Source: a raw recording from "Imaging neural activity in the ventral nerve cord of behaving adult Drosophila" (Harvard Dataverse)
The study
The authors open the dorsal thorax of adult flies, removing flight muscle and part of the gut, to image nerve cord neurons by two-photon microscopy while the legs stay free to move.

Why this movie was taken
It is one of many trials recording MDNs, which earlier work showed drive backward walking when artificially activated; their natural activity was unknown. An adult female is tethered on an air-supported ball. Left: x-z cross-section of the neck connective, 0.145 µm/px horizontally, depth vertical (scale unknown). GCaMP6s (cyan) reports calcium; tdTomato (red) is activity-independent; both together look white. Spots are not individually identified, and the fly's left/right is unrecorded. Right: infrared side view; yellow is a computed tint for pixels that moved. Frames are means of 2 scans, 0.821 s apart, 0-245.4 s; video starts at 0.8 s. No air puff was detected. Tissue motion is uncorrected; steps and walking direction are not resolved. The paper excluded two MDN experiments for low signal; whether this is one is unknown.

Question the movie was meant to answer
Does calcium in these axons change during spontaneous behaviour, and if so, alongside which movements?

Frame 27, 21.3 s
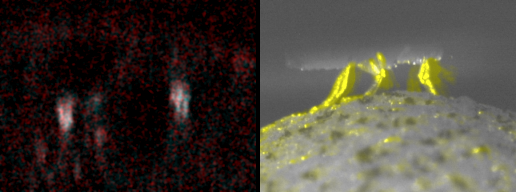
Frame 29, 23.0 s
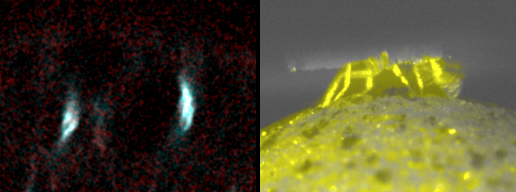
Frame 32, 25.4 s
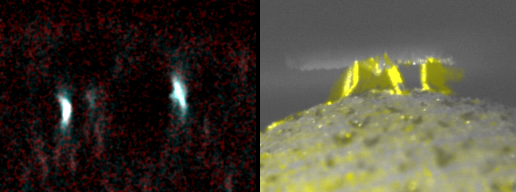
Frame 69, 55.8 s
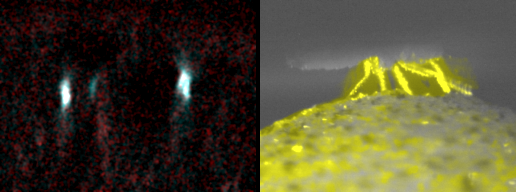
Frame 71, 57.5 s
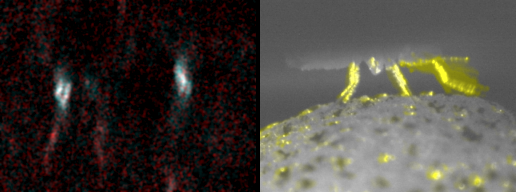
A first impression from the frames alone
Several strong MDN rises straddle a brief slowing of the ball followed by renewed drive. Seen: GCaMP6s rises relative to tdTomato as the ball slows and the legs then drive on, at four of the strongest events. The earlier analysis put the average gain across slowings at about 20%, repeated in another trial of this fly but absent in a different fly. Known: a fly must pass through low ball speed to reverse. Inference: slowing followed by drive could be a forward-to-backward switch, or a stop. Many rises have no slowing (for example 194-196 s), and some slowings have no rise (about 77 s).

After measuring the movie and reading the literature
Backward-walking neurons often brighten around brief reversals
In two flies, neurons known to drive backward walking brightened after most readable brief backward movements of the ball (30 of 40), as the original paper already reported, but slowing alone was not shown to differ from slowing with a reversal.

Moonwalker descending neurons drive backward walking when activated. The first reader saw their calcium rise as the ball slowed and walking resumed, and asked whether these were reversals or stops.

The test that would decide this fell short. Among slowings, 25 with a net reversal rose more than 16 without (+0.34 log2), but P was 0.07; against 25 non-reversals and stops it was 0.055. Full-rate video and optic-flow records were not available.

What is seen: all four named slowings show a rise, and the 20 slowings in this movie average 23%, 13 of them up. The effect repeats in two of three other movies, including one trial of a different fly, so the statement that it is absent there is only half right. Of the four named events, one (234 s) is a clear reversal; the other three are near halts with 1-3 degrees backward.

Direction can be partly recovered. I registered successive snapshots on a fitted sphere; planted rotations returned the right sign in 20 of 20, mismatched frames scored low, and about half of intervals are readable. A rise followed 30 of 40 backward onsets. Small backward rotations exceed forward ones of equal size by 0.33 log2 units pooled over four movies, with none of 2000 shifts as large. This survives matching for ball movement and removing air puffs. At the strictest match cut it weakens to 0.23 (P=0.03), with no single movie significant. In the main movie alone it is borderline (P=0.06), and there the red channel also shifts (+0.17, P=0.025), so some tissue motion may contribute; red is flat in the other three. The averaging of two scans, 0.82 s spacing and single snapshots cannot easily create the association but do hide short reversals and the order of events.

Reversal is the best account of the average, but many rises have no readable reversal, and in this movie the steepest rises are no more often near one than chance (0.20 against 0.23). Slowing or stopping may add its own rise. Cause is untested.

The association is the source paper's own result: MDNs active before brief backward walking, in three flies, with event-aligned ball velocity described in the Fig. 4 caption. Nothing biological is left as new in the finding.

One weak lead: in trial 1335 MDN ratio stays high for about 19 s of stillness beyond the first 3.3 s. Thirteen of 13 still bouts lie above the moving median, but most are short, four of five in the main movie decline, and the long plateaus come from one fly. Original optic-flow traces and more flies would test it.

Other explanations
1. Slowing or stopping itself raises MDN activity, with reversal only a part: 0.3. For: the class contrast is not significant; 35 non-reversal slowings still average +0.13 (19 up); all 13 of 13 still bouts of two or more frames lie above the moving median (x1.07 to x5.96), though carry-over from before the bout is included. Undetermined slowings in the main movie rise as much as reversals (+0.50, n=4, v +0.40, n=8). Against: full stops average +0.08 (n=9) and readable non-reversals +0.05 (n=16; 8 up). 
2. Turning: 0.1. For: 30 deg yaw at 67 s. Against: pitch-free turning intervals +0.13, +0.12, -0.07, 0.00, none significant. 
3. Tissue motion, focus, averaging or saturation: 0.1 for the main movie, 0.05 for the rest. For: ratio-red correlation 0.36-0.44 and the red difference of +0.17 in the main movie; pooled red difference +0.06, P 0.05. Against: red difference 0.04, 0.01 and 0.00 in the other three; ratio hardly follows axon displacement (r -0.17 to 0.13); unsaturated pixels give the same result. 
4. Picking striking events: 0.05. Against: the automatic rule beats time shifts in 3 of 4 movies.

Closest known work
PMC6197219 (opened), the nearest: same data set and same association, with measured ball velocity; it aligns on calcium events, not slowings. Left as new: only the slowing-based view and a partial recovery of direction from snapshots, neither a new biological result. 
PMC7710706 (opened by passages): cites that paper as showing sustained MDN calcium during backward walking. 
PMC9605690 (opened by passages): many descending axons in a similar preparation; backward walking not analysed because scarce and brief; a very small fraction of neurons encode resting. 
PMC13001486 (opened by passages): synchronous MDN firing needed to start backward walking. 
PMC6097840 (abstract only): larval MDNs drive backward and inhibit forward locomotion. 
PMC11446846 (abstract only): halting circuits; MDN not named in the abstract.

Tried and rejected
Starting instead from the steepest ratio rises: a readable backward interval was not commoner than base in the main movie (0.20 v 0.23, 15 events), but was in 1443 (0.54 v 0.19, 13), 1305 (0.36 v 0.25, 11) and 1335 (0.10 v 0.04, 10). So many rises, especially in the main movie, have no readable reversal (for example 83.7, 105.1 and 136-138 s). 
Some reversals have no rise: 77.2 s (+6 deg, -0.09) and 29.6 s (+3 deg, +0.05). 1335 has a non-reversal slowing that rises +0.66. 1305 stops rise as much as its reversals (+0.45, n=3, v +0.42, n=8). 
An earlier threshold check (z>7 v z>9 on refined scores) selected identical intervals and tested nothing; a check replaces it. A 51 deg match at frame 263 of the main movie rests on small overlap and lies outside the size limits of the pooled interval tests.

